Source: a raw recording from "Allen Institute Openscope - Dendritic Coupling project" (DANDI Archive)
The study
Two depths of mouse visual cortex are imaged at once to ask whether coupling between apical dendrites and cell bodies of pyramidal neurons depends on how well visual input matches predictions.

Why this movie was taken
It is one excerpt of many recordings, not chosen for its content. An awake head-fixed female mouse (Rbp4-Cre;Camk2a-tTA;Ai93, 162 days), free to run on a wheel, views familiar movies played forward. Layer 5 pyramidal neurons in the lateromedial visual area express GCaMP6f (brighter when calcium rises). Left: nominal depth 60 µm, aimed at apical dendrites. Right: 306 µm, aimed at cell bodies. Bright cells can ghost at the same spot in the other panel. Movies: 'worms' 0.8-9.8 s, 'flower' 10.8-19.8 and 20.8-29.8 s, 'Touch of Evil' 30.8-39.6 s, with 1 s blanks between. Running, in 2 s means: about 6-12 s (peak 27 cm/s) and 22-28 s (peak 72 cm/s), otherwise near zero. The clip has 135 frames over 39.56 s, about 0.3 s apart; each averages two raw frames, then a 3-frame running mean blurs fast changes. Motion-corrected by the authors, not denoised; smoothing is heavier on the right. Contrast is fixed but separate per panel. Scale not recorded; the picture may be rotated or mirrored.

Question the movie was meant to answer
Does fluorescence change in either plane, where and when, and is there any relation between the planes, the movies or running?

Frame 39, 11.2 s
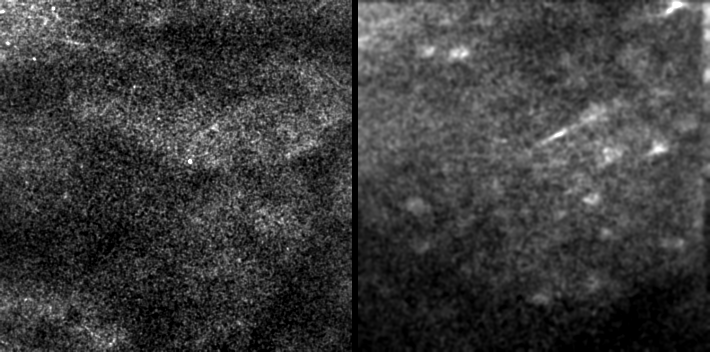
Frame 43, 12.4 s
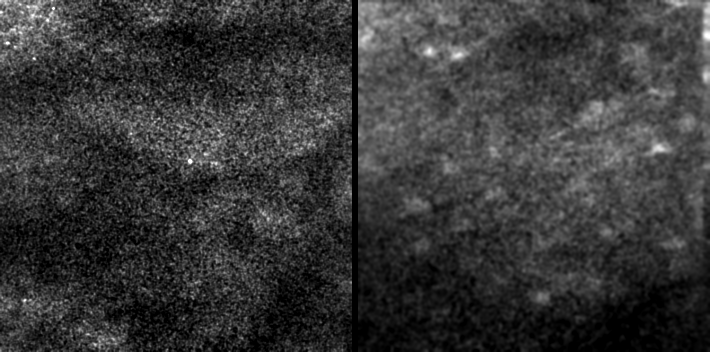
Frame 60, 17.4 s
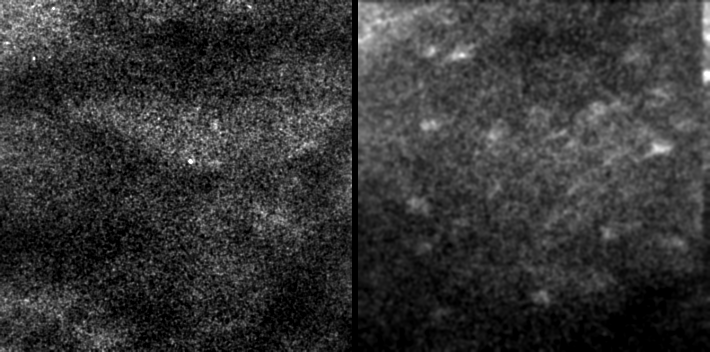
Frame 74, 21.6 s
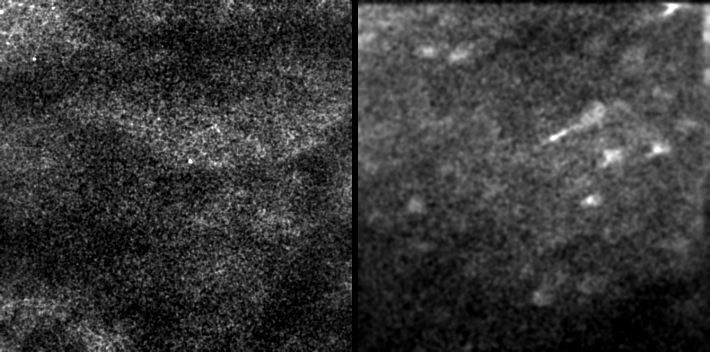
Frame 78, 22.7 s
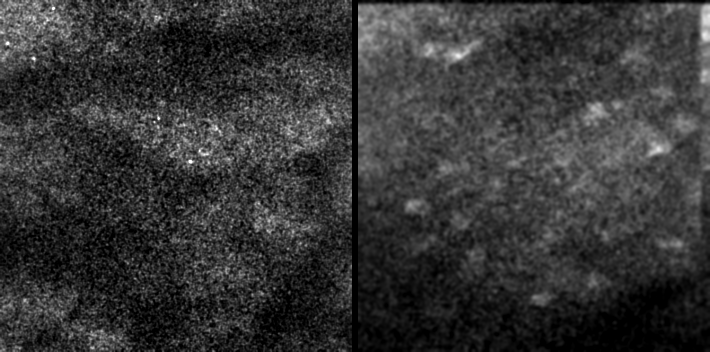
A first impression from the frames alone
The 'flower' onset group is spatially exact across showings, yet one member can be active without the others. Seen: the same structures light in the same positions at about 10.9-11.8 and 21.0-21.8 s, first with running and then near rest. At 0.0 s the slanted process is bright while the structure beside the fork and the spot below it are not. Inference: the group is probably several cells recruited together rather than branches of one neuron, or else one neuron whose process can be active locally. The absence of the group at 'worms' and 'Touch of Evil' onsets argues against a generic onset signal.

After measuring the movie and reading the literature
Same few structures light at 'flower' movie openings
In one recording, the same four small structures deep in a mouse's visual cortex lit up together at both of the two 'flower' movie openings, and one of them was also bright without the other three as the recording began, which suggests, but does not prove, that they do not all belong to one nerve cell.

What cannot be tested here comes first. There is no z-stack, so whether the four structures belong to one neuron is unknown; the excerpt holds two 'flower' openings and one lone event; cause and circuit mechanism are untested.

What is seen is clear. Natural movies drive visual cortex sparsely, and in this layer 5 plane 4 of 4 named structures brighten at 2 of 2 'flower' openings, by 10.6-14.7 noise units. Without choosing positions, the frames at 11.5 and 21.6 s are the most alike of all well-separated pairs. None of 400 misaligned window pairs, and 0 of 5 different-title opening pairs, shares as many sites.

One member can be bright without the rest, in one event. At 0.0 s the process is at 0.5-0.7 of its opening size, the others at or below baseline. Fading of a joint event should have left them brighter: at a similar stage after each opening they stood at 0.36-0.80. The process also rises faintly alone in the blank before the second opening. 

Several measurements go against stronger readings. Corner, process and spot respond weakly to 'worms', so 'absent' is too strong. The slanted line is crossed by other sources that light alone, yet the brightness profile at 0.0 s matches late frames of the openings, so I no longer take it as a sign of a different neurite. Frame 1 matches the median image slightly less well than usual (0.79).

Could processing create this? Raw-frame averaging and the running mean cannot create repeats 10 s apart, but they blur timing to about a second, hide any order among the four, and spread one bright moment over frames 1-3. The excerpt start removes the lone event's beginning. Fixed contrast clips only the brightest points. The repeated pair is not a splice: r is 0.48, not 1.

Other recordings give mixed support. A same-title opening repeat exceeds the control in 1 of 3 movies opened, is borderline in 1 and absent in 1, the last from another mouse. Later moments of the same title repeat too. So I claim a 'flower'-locked group in this field only, not a rule for openings.

Best reading, inferred: more than one cell driven by the same movie moment, about 70%. One neuron with local activity is about 15%; published layer 5 V1 imaging finds branch-specific events rare. The nearest paper I opened, PMC8397750, already describes precisely timed sparse movie episodes in V1. Only the instance, in layer 5 of LM, is new. No source paper was found.

Session-long traces over every 'flower' showing, plus a z-stack, would decide it.

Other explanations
1. All four are one neuron, and 0.0 s is local activity in one process: about 15%. For: near-identical timing at both openings; the 0.0 s profile matches the same process late in an opening. Against: structures up to about 160 displayed px apart; branch-specific transients under 3% in layer 5 V1 apical tufts (PMC6974354), a different compartment and area.
2. 0.0 s is decay of a full-group event: about 5%. For: 0.69, 0.52, 0.26 is a falling course and the start is cut off. Against: the process fades first in 2 of 2 openings, so the others should still be bright.
3. Depth shift or motion: about 4%. For: frame 1 matches the median image at 0.79, just under the 5-95% range 0.80-0.86; single landmarks vary by about 1 SD. Against: frame 1 averages fewer raw frames, frame 2 matches at 0.85, openings 0.83-0.87, no common landmark change, shifts <=0.5 px.
4. Running: about 3%. First opening in a 5 cm/s bin, second in a 0 cm/s bin; the 72 cm/s bout does not recruit the group.
5. Generic onset drive as a partial contributor: 15-20% (may coexist). For: weak 'worms' response. Against: 0 of 1 at 'Touch of Evil'.
6. Crosstalk from the upper plane: under 2%; left signal there is at most 3.7 z.

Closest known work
NEAREST, opened at matched passages: PMC8397750. Same: repeated natural movies evoke sparse activity in brief, precisely timed episodes in single neurons of awake mice. Differs: V1 L2/3, many trials and weeks. Left as new here: only the instance, four structures in L5 of LM at two openings, with one lone event.
PMC8397766 (opened at matched passages): reliable V1 responses to repeated movies, drifting over weeks. Differs: area and time scale.
PMC6974354 (opened at matched passages): strong soma-dendrite coupling in V1 L5; branch-specific transients under 3%; overlapping dendrites excluded as they can mimic local signals. Bears on the lone event; differs in area and compartment.
PMC10860604 (opened at matched passages): sister project, Gabor and flow stimuli; the search for natural movies found no result.
PMC10619982 (opening of abstract only, a check, not opened): movie-fields of single units.
PMC8376248 (opening of abstract only, a check, not opened): ensembles in evoked and spontaneous L2/3 activity.

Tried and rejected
- Brightness profile as proof of a different neurite at 0.0 s: withdrawn; frames 42 and 75 show the same ratio. 
- Residual test (0 of 245 nulls): rejected; the two openings fitted to each other leave similar residuals (14.5-18.1 versus 14.9-20.6).
- Centroid shift along/across the line: P=0.15 and 0.09.
- Opening repeats as a general property: not supported. Only 2 of 7 same-title pairs in 4 movies exceed misaligned windows at P<0.05; counts 4,4,1,4,3,1,1 against a total of 4 in 21 different-title pairs, most of them (3) in the other mouse.
- Opening as a special moment: later same-title windows repeat too; in rec_15984274 the strongest repeats, 6.8/17.7/26.6 s, are not onset-linked.
- Apical plane: best pair is also 11.5/21.6 s but r only 0.08, too faint to interpret.

